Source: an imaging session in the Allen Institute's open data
# Inhibitory cells in visual cortex keep working on a picture that does not move

A striped pattern appears on a screen and stays there. One might expect visual cortex to signal its arrival and then lose interest. The inhibitory neurons in this mouse's primary visual cortex (V1) did signal the arrival, within about a tenth of a second, and almost at once showed which picture it was. But that pattern of activity went on strengthening for three to four seconds, and they still held it at fifteen seconds. Some cells began their main response only after a pause of more than a second.

The strongest feature of this held pattern was one the task never asked about. Two gratings of the same orientation, one a half-turn of the other, were told apart by 71% of the cells, although a second such pair was told apart by only 7%. The two orientations, the difference that earned water, were distinguished by 53%.

## The circuit and the experiment

Inhibitory neurons are a minority in cortex, but they govern how strongly their neighbours respond. In the textbook scheme, parvalbumin (PV) cells inhibit the cell bodies of excitatory neurons and somatostatin (SST) cells inhibit their dendrites. VIP cells mainly inhibit other inhibitory cells, and layer 1 has inhibitory types of its own. In this mouse the calcium indicator jGCaMP8s was targeted to all of these classes together, so no cell below can be assigned to a type.

Eight planes were imaged at 9.5 frames per second for an hour. They formed a column 400 µm wide, from 38 to 324 µm deep, spanning roughly layer 1 to the bottom of layer 2/3. The account rests on 519 cell bodies with usable signal. Activity is fluorescence above each cell's baseline (% ΔF/F), and a "point" is one percentage point of it. Shading in the figures is the standard error across trials.

The mouse, a female of four and a half months, was head-fixed on a running disc. She was at the first stage of a change-detection task in which water must be earned. In the published protocol, a stationary square-wave grating with bars 12.5° wide fills the screen, with no blank between one grating and the next (Garrett et al., 2020, eLife). Here the grating turned by a right angle 282 times, typically every 9 s. A lick within a second of the turn earned water, and a premature lick postponed the turn.

There were four gratings: 0°, 90°, 180° and 270°. They make two pairs of twins, each pair sharing an orientation. A grating never changed directly into its twin.

For 25 minutes the mouse rarely ran, licked often and caught 42 of 74 changes (57%). After that she ran about half the time and caught only 28 of 191 (15%). The other 17 changes came with free water.

## 1. Most cells distinguish two gratings of the same orientation

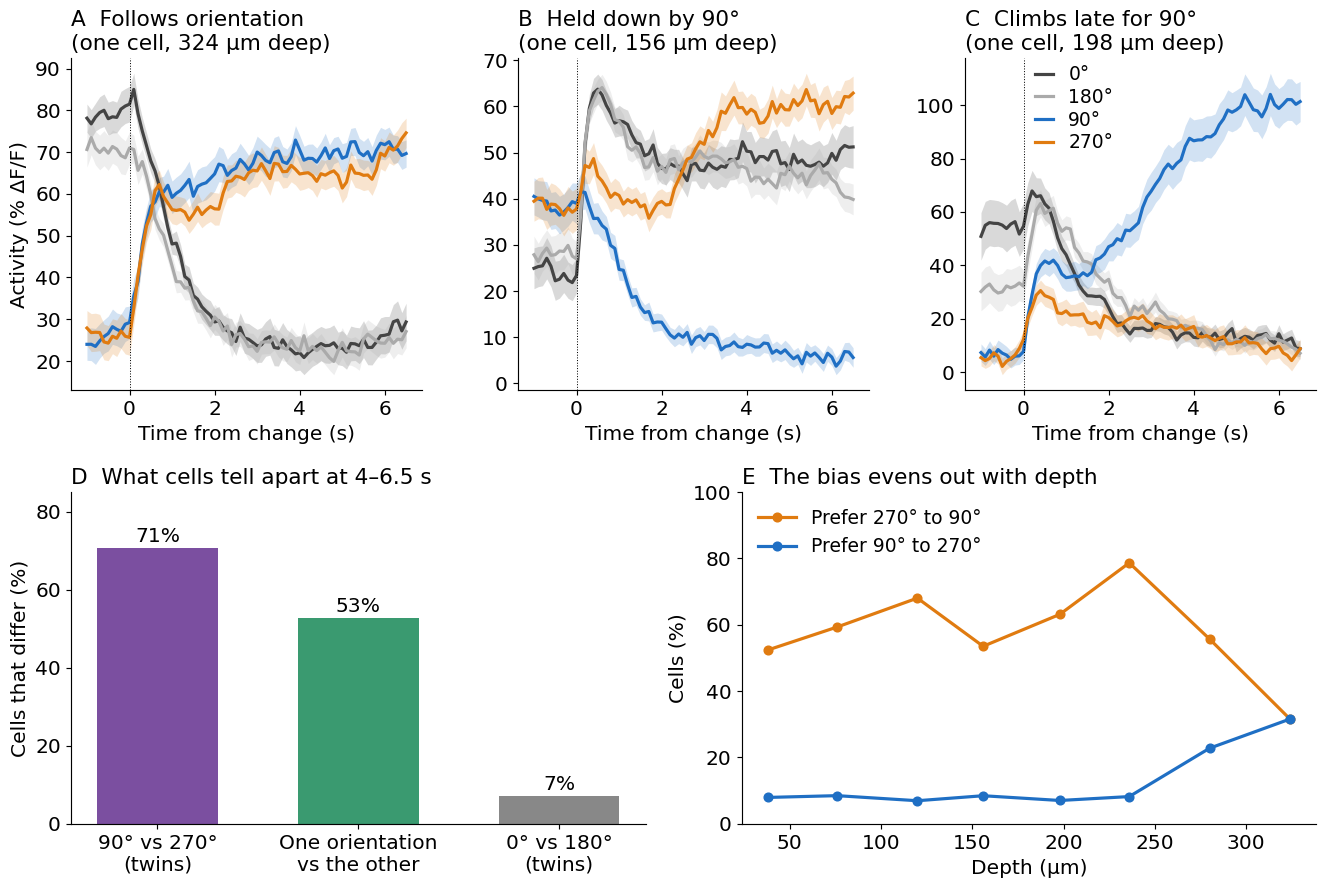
Between 4 and 6.5 s after a change, long after the opening response, 454 cells (87%) had a level of activity that depended on which grating was showing. This allows for running, licking and time in the session.

Some cells behaved conventionally, following orientation and treating twins alike (panel A). More often, a cell treated 90° and 270° as different stimuli (B, C). In all, 367 cells separated these twins, 274 separated the two orientations on average, and just 37 separated the other twins, 0° and 180° (D). Often one twin carried the orientation difference: in only 17% of cells were 90° and 270° both reliably above, or both below, the other pair. The median cell differed by 13 points between 90° and 270°, against 5.5 points between orientations.

On held-out trials the population identified orientation 99% of the time, and 90° versus 270° also 99% of the time. Even the weak 0° versus 180° difference could be read on 82% of trials, where chance is 50%.

The mouse ran and licked no differently under 90° and 270°. The cells' preferences were similar in rest and running (correlation 0.84 across cells), and early and late in the hour (0.76). They did not simply come from the glow of the surrounding axons and dendrites, the neuropil: 300 cells still separated the twins once that was accounted for.

The probable explanation is the position of the bars. A half-turn can put white bars where black ones were. Neurons in this small column view overlapping patches of screen, so one twin may place a bright bar over that region and the other a dark bar. PV cells are known to be broadly tuned for orientation (Znamenskiy et al., 2024, Neuron), as expected of cells that pool many neighbours. Pooling averages away orientation preference, but it would preserve whatever the neighbours share, such as local brightness. The displayed images were not available, so this is an inference.

Why only one pair of twins? By the usual display convention, 90° and 270° are the horizontal gratings. Head-fixed mice make their rapid eye movements almost entirely sideways (Zahler et al., 2021, eLife). Such movements would leave horizontal bars in place on the retina and shift vertical ones. In keeping with this, preferences between 0° and 180°, though noisy to begin with, barely carried over from rest to running (correlation 0.12). It remains a guess, since eye position was not available, and a column that happened to view the edge of a vertical bar could give a similar result.

## 2. The upper layers share a preference, and deeper cells divide

Of the 367 cells that separated 90° from 270°, 301 preferred 270°. So did the neuropil around virtually every cell. The mean activity of the whole population was 34% under 270° and 26% under 90°.

The other 66 cells went against their surroundings and preferred 90°. They made up a steady 7–8% of cells in each of the six planes from 38 to 236 µm. Their share rose to 23% at 280 µm and 32% at 324 µm (panel E). There the two camps were level, though the exact balance depends on how much neuropil is subtracted. The preference itself was not created by that subtraction, because 58 of the 66 leaned the same way in raw fluorescence. Stray light from the screen could not push neighbouring cells in opposite directions either.

Cells that separated the orientations also became commoner with depth, from 37% in the top plane to 72% in the bottom one. Yet layer 1 was well informed: the top plane alone identified the orientation on 95% of trials.

The deepest cells lie nearest layer 4, where input from the thalamus still separates light from dark. They may sample that input selectively, while the cells above receive a more blended version. A changing mixture of cell types with depth would serve equally well as an explanation. Each depth is represented by only one plane, and the top two drifted in focus.

## 3. The pattern builds for seconds and does not fade

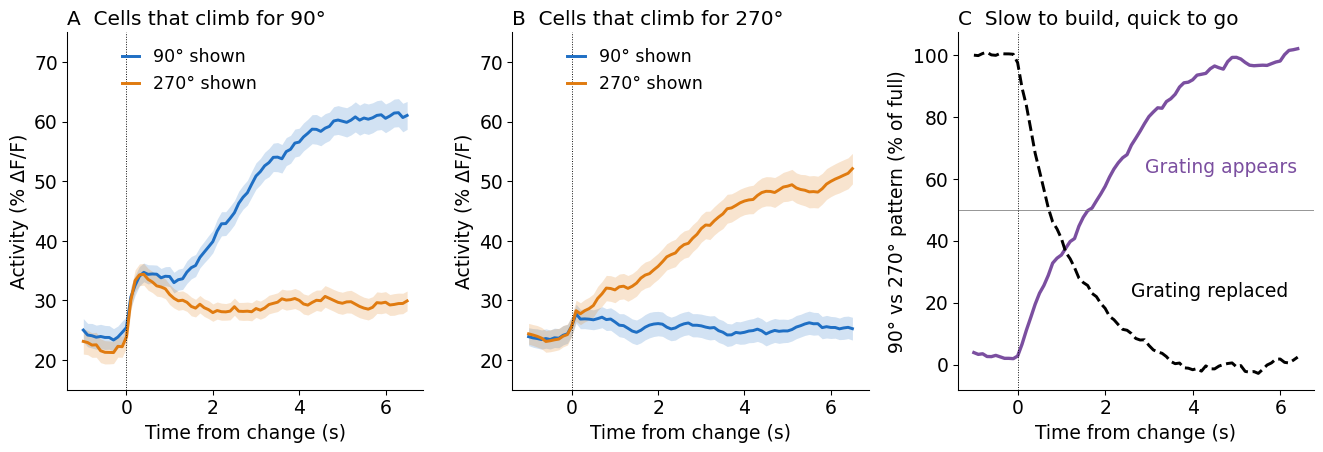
Sixty-four cells (12%) climbed substantially between about 1 s and 5 s after the onset of 90° or 270°, more than they did for the other gratings. Twenty-two climbed for 90° and 44 for 270°, with two in both groups. The figure shows such cells on trials that played no part in choosing them.

The 90° group had a striking time course (panel A). These cells first stepped from 25% to 34%, whichever twin had appeared. Under 270° they then sagged. Under 90° they held that level until about 1.5 s and climbed to 60% by 5 s. The 270° group rose more steadily, from 32% at 1 s to 50% at 6 s (B).

The population did not need this long to tell the twins apart: the first 0.3 s identified the twin on about 90% of trials. But the held pattern took 1.7 s to reach half strength (95% interval 1.2–2.1 s), and fell to half in 0.8 s when the grating was replaced (0.7–1.0 s; panel C). Part of that lag belongs to the sluggish calcium signal. In firing estimated from it, about 60% of the pattern arrived within the first second and the rest by about 3 s. Simple smoothing cannot explain that second phase, since it would slow rise and fall alike.

The 90° climb occurred with and without reward, and on trials with no licks. It was present when the mouse hardly moved, at a little over half the size it reached during running. A general expectation of the next change cannot account for it, since it depended on which twin was showing.

Once built, the pattern stayed. When a grating remained for more than 15 s, usually because the mouse kept licking, the twin pattern was about as strong at 13–15 s as at 4–6.5 s. At that late time the cells gave the correct orientation on 66 of 66 occasions, and told 90° from 270° on 32 of 33.

Other work has found that VIP cells, PV cells and a subset of SST cells grow more responsive during 10 s of a high-contrast drifting grating (Heintz et al., 2022, Nature Communications). This session shows a similar slow growth with a stationary picture, and shows that it can be specific to one of two same-orientation gratings. One possible mechanism is gradual release, in which the cells that inhibit the late climbers adapt. Facilitating excitatory synapses, or slow light adaptation in the retina, could also do it.

## 4. A change excites most cells briefly and suppresses many for seconds

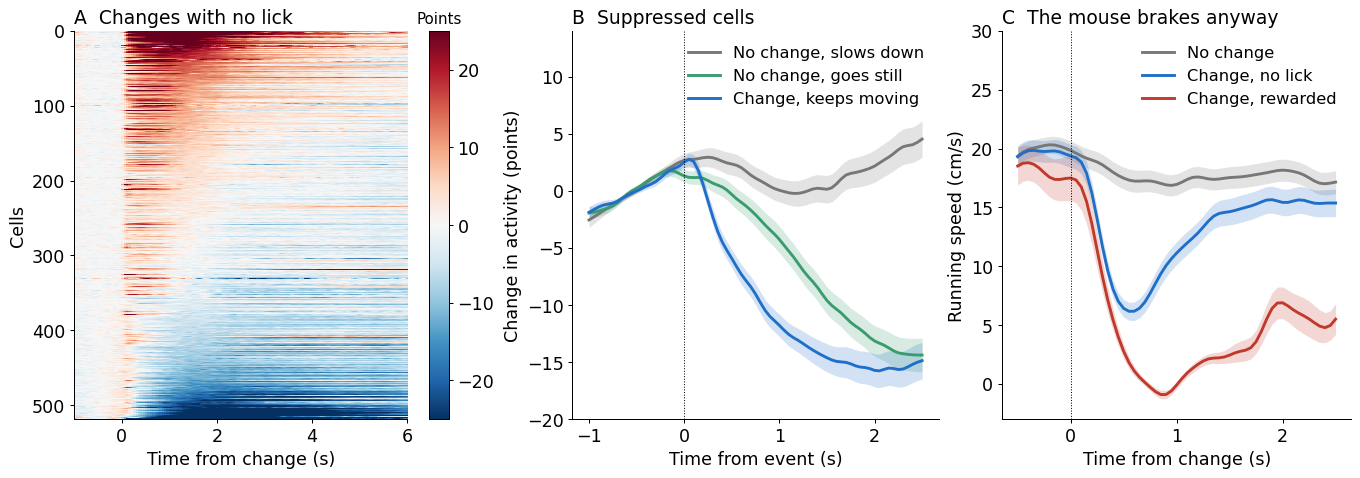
The opening response was fast and broad. Population activity peaked about 100 ms after the logged change, a time uncertain by tens of milliseconds. In the first 0.3 s, 366 cells (71%) were excited, and 293 were excited by turns to either orientation. The burst averaged 9 points in the two deepest planes and 5 points above them. Sham changes, in which the grating stayed the same, produced almost nothing.

The population then split (panel A). On 158 missed changes with no licking around them, 182 cells (35%) were above their earlier level at 1–2 s and 151 (29%) were below it. The suppressed cells, which had been creeping upward, fell on average from 47% to 34%, and had not recovered at 6 s. They occurred at every depth. Some had simply lost their preferred orientation, but 84 were suppressed by turns to either orientation.

The mouse often slowed at a change, and these cells might merely have followed her legs (panel B). Like the rest of the population, they did fall when she went completely still with no change on the screen, by 9 points at 1–2 s. But merely slowing from a run did not lower them. And on 72 changes through which she kept moving, suppressed cells identified on other trials fell by 14 points while the remaining cells rose by 8.

One possible cause is inhibition between inhibitory cells. SST and VIP cells inhibit each other, and VIP cells in V1 can be suppressed by high-contrast gratings (Millman et al., 2020, eLife). A fresh grating could recruit one group, which then holds the other down. That the suppressed cells are VIP cells is a guess, and they could instead be losing excitation.

## 5. The cells and the legs register changes that the tongue ignores

By her score, the mouse had largely stopped detecting changes in the second half of the hour. Her running says otherwise (panel C above). On 92 missed changes that arrived while she ran, she began braking after about 0.2 s and slowed from 20 to 7 cm/s. She at least halved her speed on 75% of these trials, against 23% of comparable moments with no change. In the last ten minutes she still did so on 69%.

The inhibitory burst was just as durable. It averaged 6.0, 5.7, 6.8 and 6.3 points in the four quarters of the hour, so it did not habituate over 282 changes. Nor did it depend detectably on how long the previous grating had been showing. The cells identified the held orientation on 99% of missed trials.

The burst was somewhat larger on hits than on misses, 7.5 against 5.7 points. A difference remained after allowing for running, time and prior activity (p = 0.02), though no single cell showed it reliably. It need not reflect better seeing. The typical successful lick came at 0.52 s, so the rise that precedes licking, described below, overlaps the burst.

Many misses therefore arose after the change had been seen, perhaps because thirst had waned or the link between change and licking was still weak. The braking could be an innate orienting response or a learned one. This session cannot say which, or whether V1 drives it.

## 6. The population is as active during fidgeting as during running

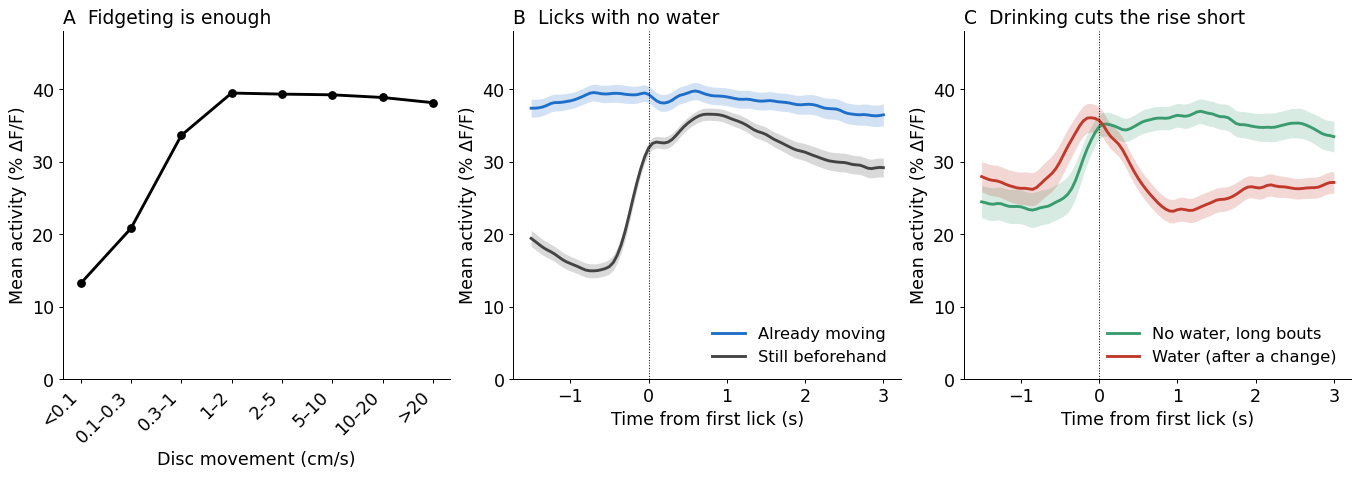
Running is known to raise the activity of PV, SST and VIP cells during visual stimulation (Pakan et al., 2016, eLife). Here nearly all of that rise happened at speeds too low to call running (panel A). Away from licks, mean activity was 13% with the disc motionless, 39% when it moved at 1–2 cm/s, and 38% above 20 cm/s. The first step raised activity in 96% of cells. It was also present within the last 35 minutes alone.

Between fidgeting and fast running, about a tenth of the cells rose by more than half their standard deviation, and another tenth fell as much.

One shared fluctuation accounted for 30% of the variance in the cells' activity. It correlated 0.24 with running speed and 0.47 with whether the disc moved at all, which still leaves most of it unexplained. A broadcast arousal signal, such as acetylcholine or noradrenaline, is a plausible cause, but neither these nor pupil size were available here.

## 7. Inhibitory cells rise as the mouse stirs to lick, and fall back as she drinks

The mouse began 243 bouts of licking with no recent change to prompt her and no water to collect. About 0.4 s before her tongue touched the spout, the population started to rise. In the last quarter second, 457 cells (88%) were elevated, and the mean rise was 6 points.

This average mixes two cases (panel B). In just over half the bouts she had been still, the disc began to move as the cells rose, and activity gained 12 points. When she was already moving, it gained less than 1 point. The rise is therefore most likely the activation of the previous section, rather than a signal for licking itself.

It was the same size under both orientations, which argues against sideways eye movements sweeping bars across the retina. Eleven cells dipped sharply at the lick, probably because the brain shifted. Such a shift is unlikely to explain the widespread rise, which outlasted even single licks by a second.

What happened next depended on the outcome (panel C). After an unrewarded lick, activity stayed high, gaining a further 2 points even in bouts of four or more licks. After a rewarded lick it fell from its peak by 12 points in about a second; 455 cells fell and only 7 rose. Roughly half of this drop is expected from the fading of the visual response, and it ended only 3 points below the level before the change. Measured from that level, 36% of cells were lower after hits than after misses, and 13% were higher.

Reward activates most VIP cells across the cortex early in the learning of an auditory task (Szadai et al., 2022, eLife). The 13% could include such cells, but the population as a whole went the other way. Drinking may be a settled state that withdraws the drive accompanying fidgeting and searching. However, rewarded bouts held more licks, typically 11 in two seconds against 4 in the long dry bouts, so water and sustained rhythmic licking cannot be separated.

## What this suggests

In this one column of one novice mouse, inhibitory cells carried three signals. A fast burst marked that the picture had changed. A growing, lasting pattern described the picture now present, perhaps down to where its bars lay. A shared rise and fall followed the animal's own activity. The two visual signals persisted while her performance collapsed.

If the bar-position reading is right, each patch of V1 carries a standing level of inhibition set by the piece of image it views, which could adjust local sensitivity to a steady scene. Shifting a horizontal grating in small steps while tracking the eye would test this. The 90° and 270° camps should trade places every bar width.

